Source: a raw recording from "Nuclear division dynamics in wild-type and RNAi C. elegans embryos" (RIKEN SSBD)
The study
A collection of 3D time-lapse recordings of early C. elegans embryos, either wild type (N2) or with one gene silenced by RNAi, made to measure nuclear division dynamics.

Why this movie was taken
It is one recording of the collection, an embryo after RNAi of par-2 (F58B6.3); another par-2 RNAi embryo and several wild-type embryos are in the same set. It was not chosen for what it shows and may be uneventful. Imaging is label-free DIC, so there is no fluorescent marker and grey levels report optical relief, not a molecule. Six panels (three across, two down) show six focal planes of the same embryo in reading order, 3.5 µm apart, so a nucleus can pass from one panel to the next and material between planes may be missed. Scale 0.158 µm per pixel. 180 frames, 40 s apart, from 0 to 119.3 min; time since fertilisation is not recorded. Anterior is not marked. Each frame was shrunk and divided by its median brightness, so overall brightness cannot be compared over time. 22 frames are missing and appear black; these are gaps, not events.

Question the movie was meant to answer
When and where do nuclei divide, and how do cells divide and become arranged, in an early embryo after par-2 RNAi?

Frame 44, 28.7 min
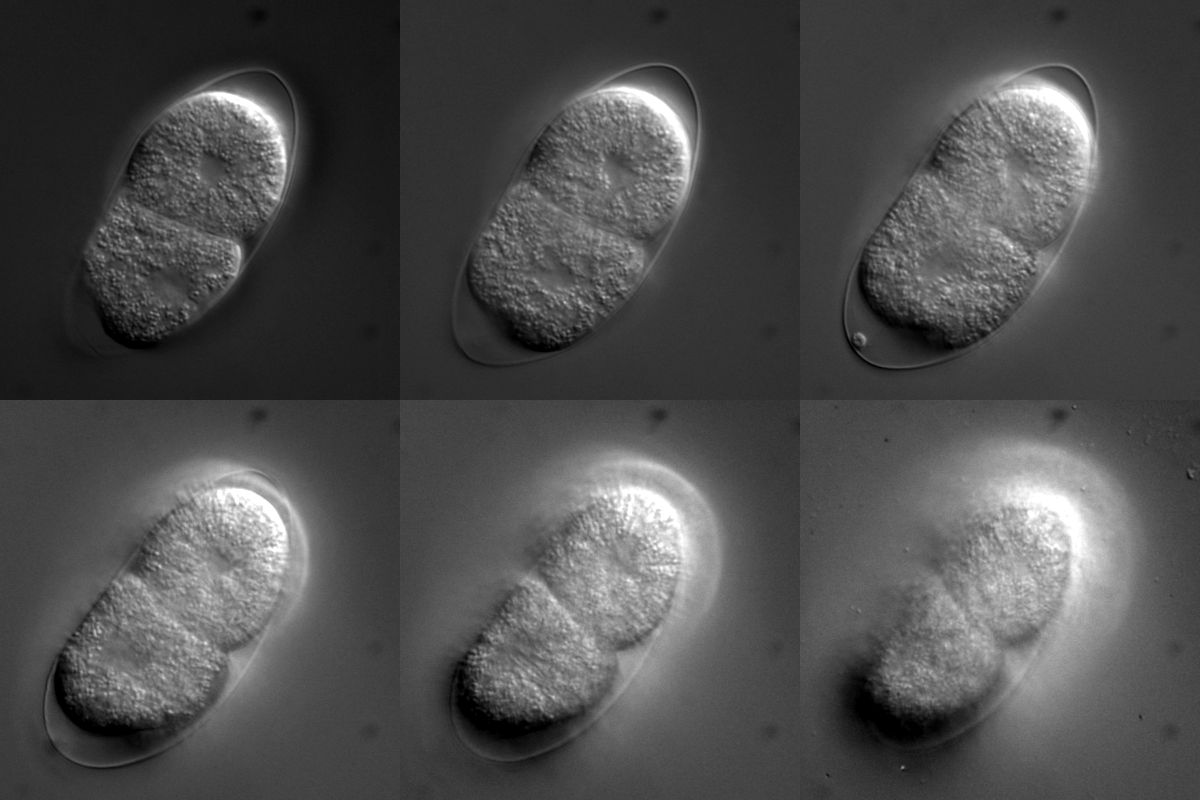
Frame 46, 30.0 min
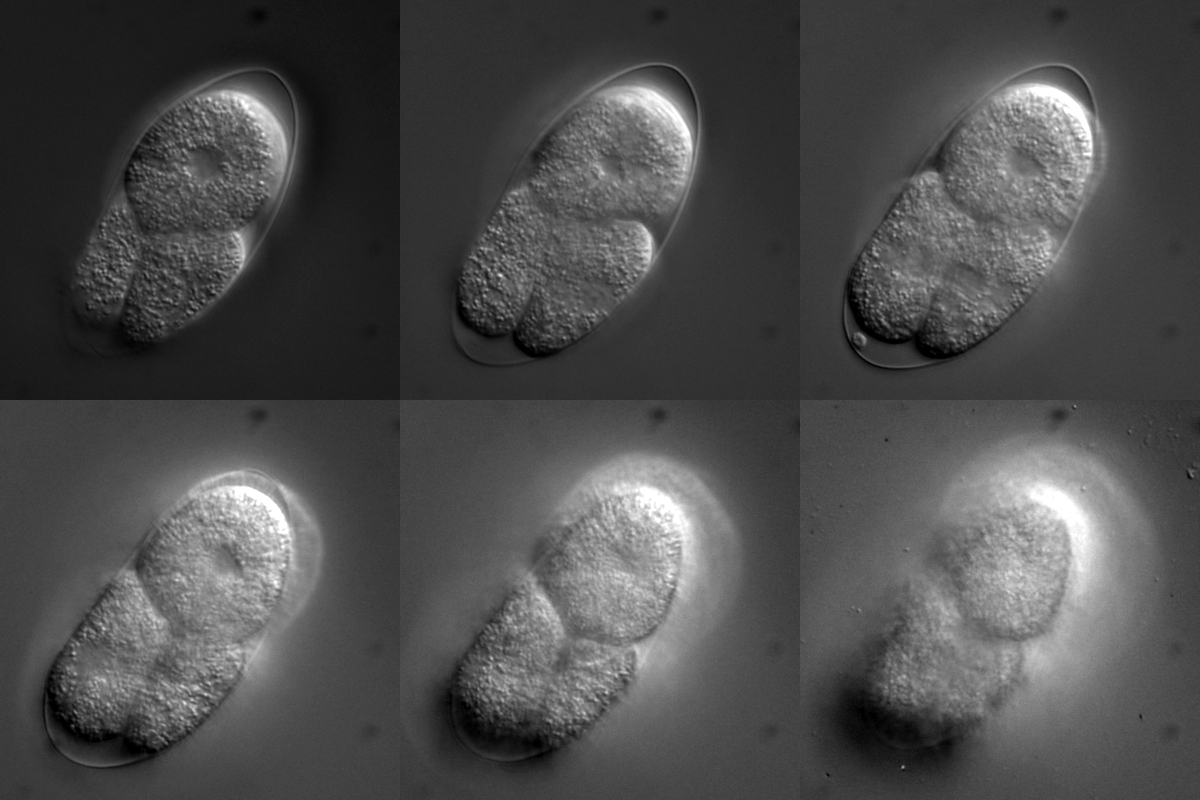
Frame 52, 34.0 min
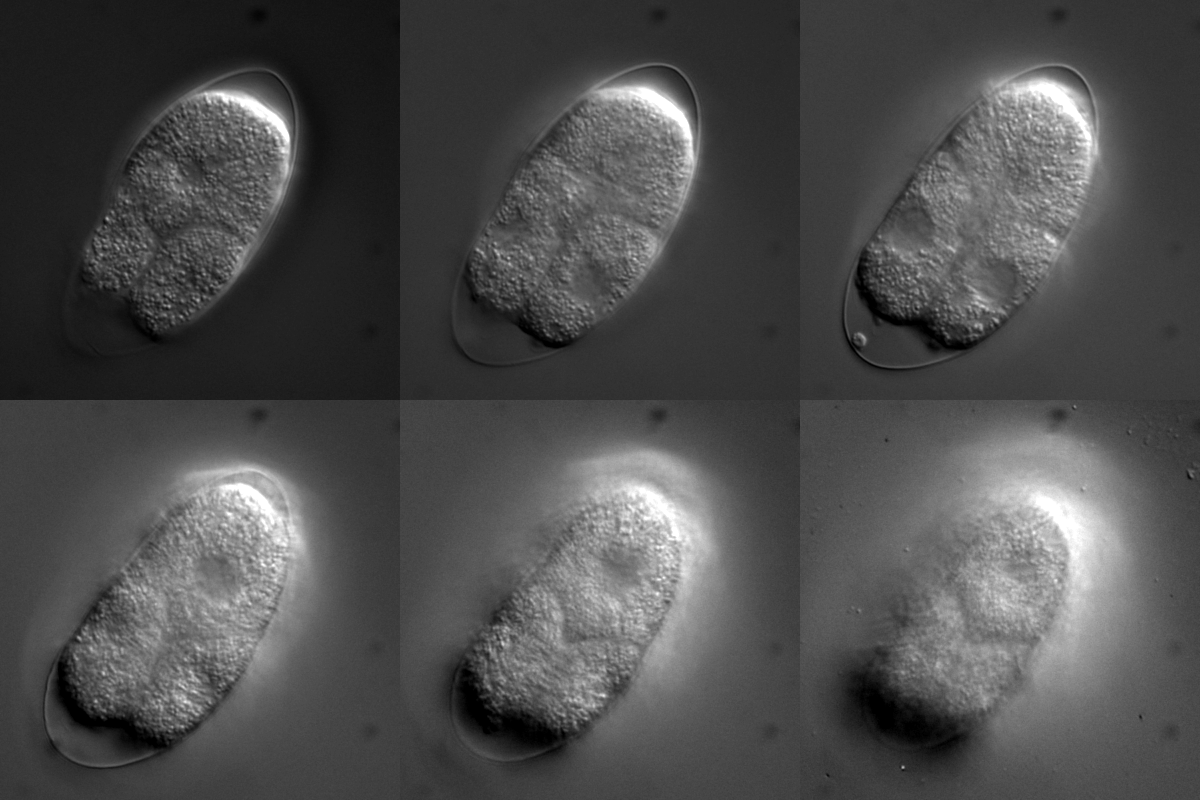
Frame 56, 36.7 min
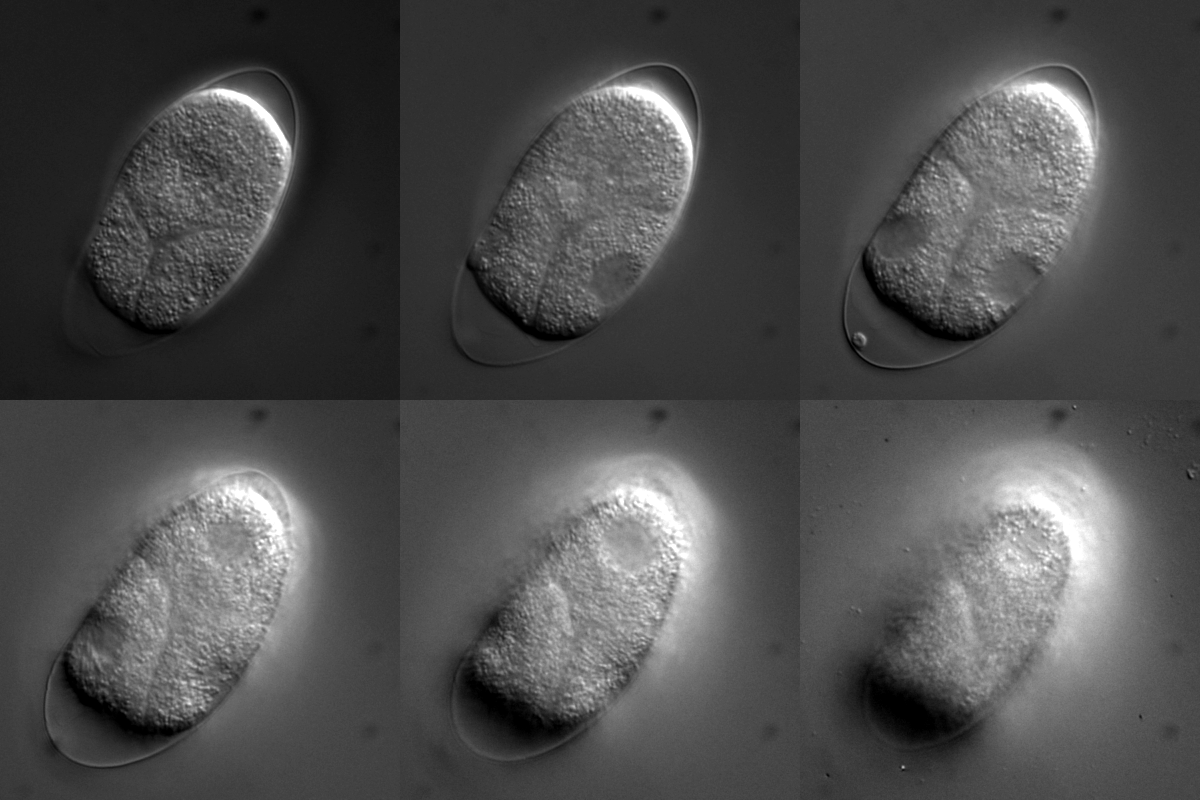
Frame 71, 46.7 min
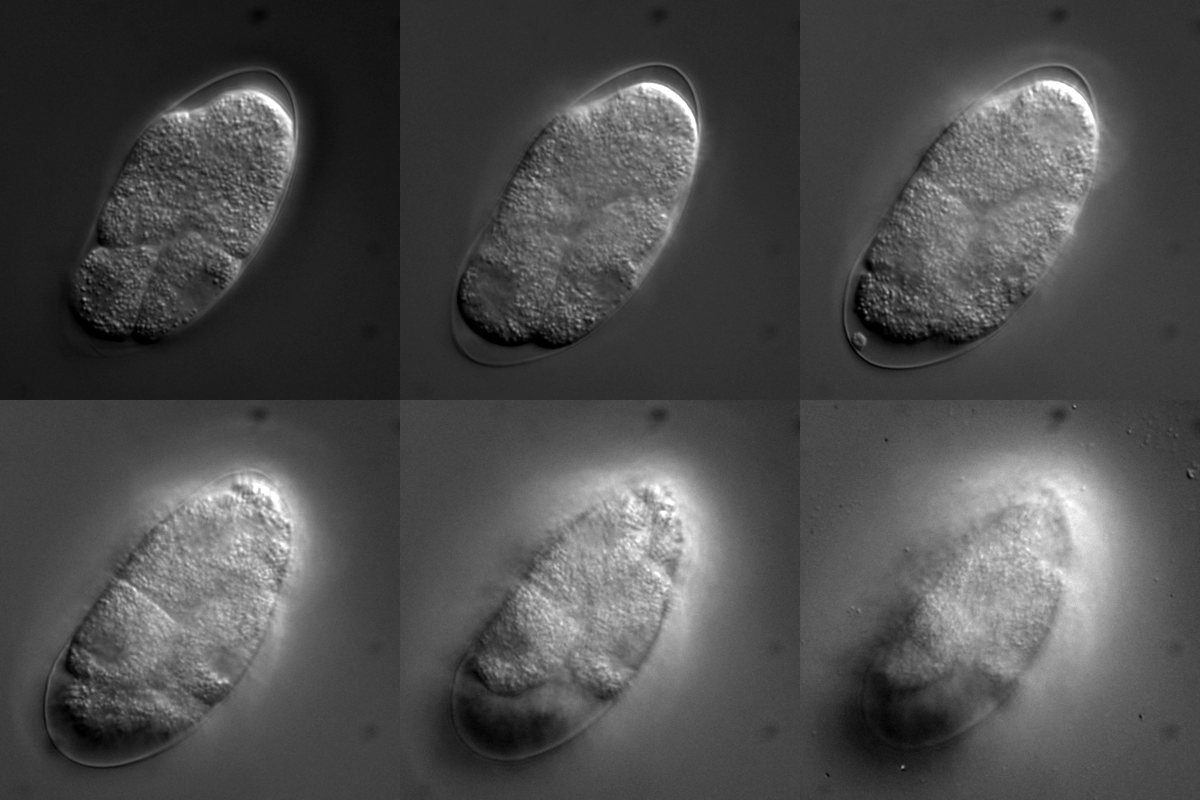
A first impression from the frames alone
Two transverse divisions pick perpendicular axes, and each half of the embryo seems to turn its axis by about 90 degrees every round, out of phase with the other. Seen: the putative anterior cell splits side by side in the focal plane (29.3-32.0 min), while the posterior cell shows smooth centres, then nuclei, stacked in depth (28.7-34.0 min). Next round, the anterior sisters place nuclei at least 7 µm apart in depth (46.7 min), while the posterior side gains a lengthwise cleft in the plane (48.0-49.3 min). Known: without posterior PAR cues, the default is orthogonal centrosome migration and spindles that stay transverse. That default does not say which of many transverse axes a cell takes, and the notes report the same perpendicular pair in the second par-2 recording. Inference: the neighbours may coordinate. The elongating anterior cell could reshape the shared contact, or the tilted first division could bias centrosome migration. A flattening mount alone would tend to make both spindles lie in the plane.

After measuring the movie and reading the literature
Worm cells divide crosswise, already known without PAR-2
In 2 of 2 worm embryos lacking PAR-2 the first two cells divided crosswise to each other, which is already described, but the claimed out-of-step quarter turns at the next round failed in the second embryo.

The strongest part of the claim did not repeat. The reader proposed that in embryos without PAR-2 each half of the embryo turns its division axis by 90 degrees every round, out of step with the other half. This fits 1 of 2 par-2 embryos. In the replicate, one lower and one upper cell divide almost in the same direction at anaphase (11 degrees apart), and later all four lower-upper pairs are within 7-29 degrees. The upper cells turned only 44-56 degrees. Even in the main embryo one upper cell divides nearly lengthwise, 15 degrees from the long axis.

The simpler part holds. The two-cell blastomeres divide along crossed, transverse directions in 2 of 2 embryos: 81 degrees apart in the main embryo, and 62-73 degrees in the replicate at frames 42-43. In the replicate the pairs then roll to about 46-51 degrees.

How the crossing arises differs between the two. In the main embryo both spindles point into depth at metaphase, 21-30 degrees apart. The lower spindle then swings, from 73 degrees out of plane to 52 in one frame interval, and its nuclei lie near the plane by frame 49. In the replicate the lower spindle already lies in the plane at frame 42. A wild-type AB cell makes a similar swing, 77 to 4 degrees, but a second wild-type movie did not show it with the same measure. So the swing resembles AB behaviour in one wild-type movie; it is not established as general.

The cause is untested. The upper spindle was already steep by frames 42-43, which speaks against lower-cell elongation setting it, though elongation could hold it there. The main embryo speaks against axes crossed from the start; the replicate does not. Two crossed pairs out of two has a chance of 1 in 4 above 45 degrees and about 1 in 9 above 60 (inference), so coordination is possible but not shown.

The nearest paper opened, Yamamoto and Kimura 2017, already describes crossed and parallel pairs in par-2(RNAi) embryos. Pimpale and colleagues report skews of about 27 degrees in both AB-like cells of anteriorised embryos. What remains is the timing in one embryo and a disagreement in the next round.

Image handling is unlikely to create the crossing: panels are separate focal planes, not projections or averages, and separate daughter nuclei confirm it. Coarse 3.5 um planes, z blur, 40 s frames, black frames and hand seeds do limit angles and could hide brief rotations. No wider group than these two par-2 embryos is claimed.

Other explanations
1. Neighbours coordinate to cross their axes. FOR: 2 of 2 crossed, and in both the earlier cell ends in the plane. AGAINST: independent transverse axes would give 2 of 2 above 45 deg with chance 1 in 4, above 60 deg about 1 in 9; parallel pairs are reported in par-2(RNAi); round two is nearly parallel in the replicate. Needs many embryos or separated cells; not testable here. 0.2.

2. The elongating first cell sets the neighbour's axis through the contact. FOR: the contact skews during division. AGAINST: U was already 70-76 deg out of plane at f42-43, before or as L began to elongate, in 2 of 2. It could still hold U there. 0.05.

3. The tilted first division biases centrosome migration. AGAINST: in the main movie the axes were only 21-30 deg apart at metaphase. It could fit the replicate, already at 62 deg at f42. No centrosome marker, so untested. 0.03.

4. Optical artefact. DIC blur does stretch round prophase nuclei in z (tilts 53-83 deg). It does not explain the result: the same fit returns 4-9 deg for the replicate L spindle, and separate daughter nuclei confirm round 1. 0.02.

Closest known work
Nearest: PMC5769634 (opened), Yamamoto and Kimura 2017. Same: par-2(RNAi), two-cell stage, transverse divisions, with crossed (C-div, more than 45 deg apart) and parallel (H-div) classes; the Fig. 8 caption indicates both are drawn and plotted. Left as new: how the crossing arises in time (1 of 2 embryos) and the next-round axes (2 embryos, which disagree).

PMC7394549 (opened), Pimpale et al. 2020: skews of 26.9 and 27.4 deg in the two AB-like cells; wild-type AB 37.5 deg. Same: AB-like cells swing while dividing. Differs: no relative angle between neighbours in the passages read.

PMC9148568 (opened): four of 62 non-par-2 embryos had abnormal division orientation, excluded. PMC7972452 (opened): spindle deviation in EMS of equalised embryos. PMC5062000 (opened): review, no relative par-2 axes in the passages read. Not opened: PMC1175842 (a nuclear-detection method) and Cheng et al. 1995 on par-2/par-3 spindles, seen only as a citation.

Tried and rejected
Prophase nuclear shape as a centrosome readout: rejected, z blur. Moment fits after furrowing: rejected in main f45-46 (false high tilts) and unstable in replicate f44-45. Wild-type P1 tilt by the same fit: unusable (ranges as wide as 1-83 deg), so I withdraw any measured P1 comparison. Two larger sensitivity runs returned nothing and were rerun smaller. Calling L anterior: unproven. Wild-type round-two axes were viewed, not measured.

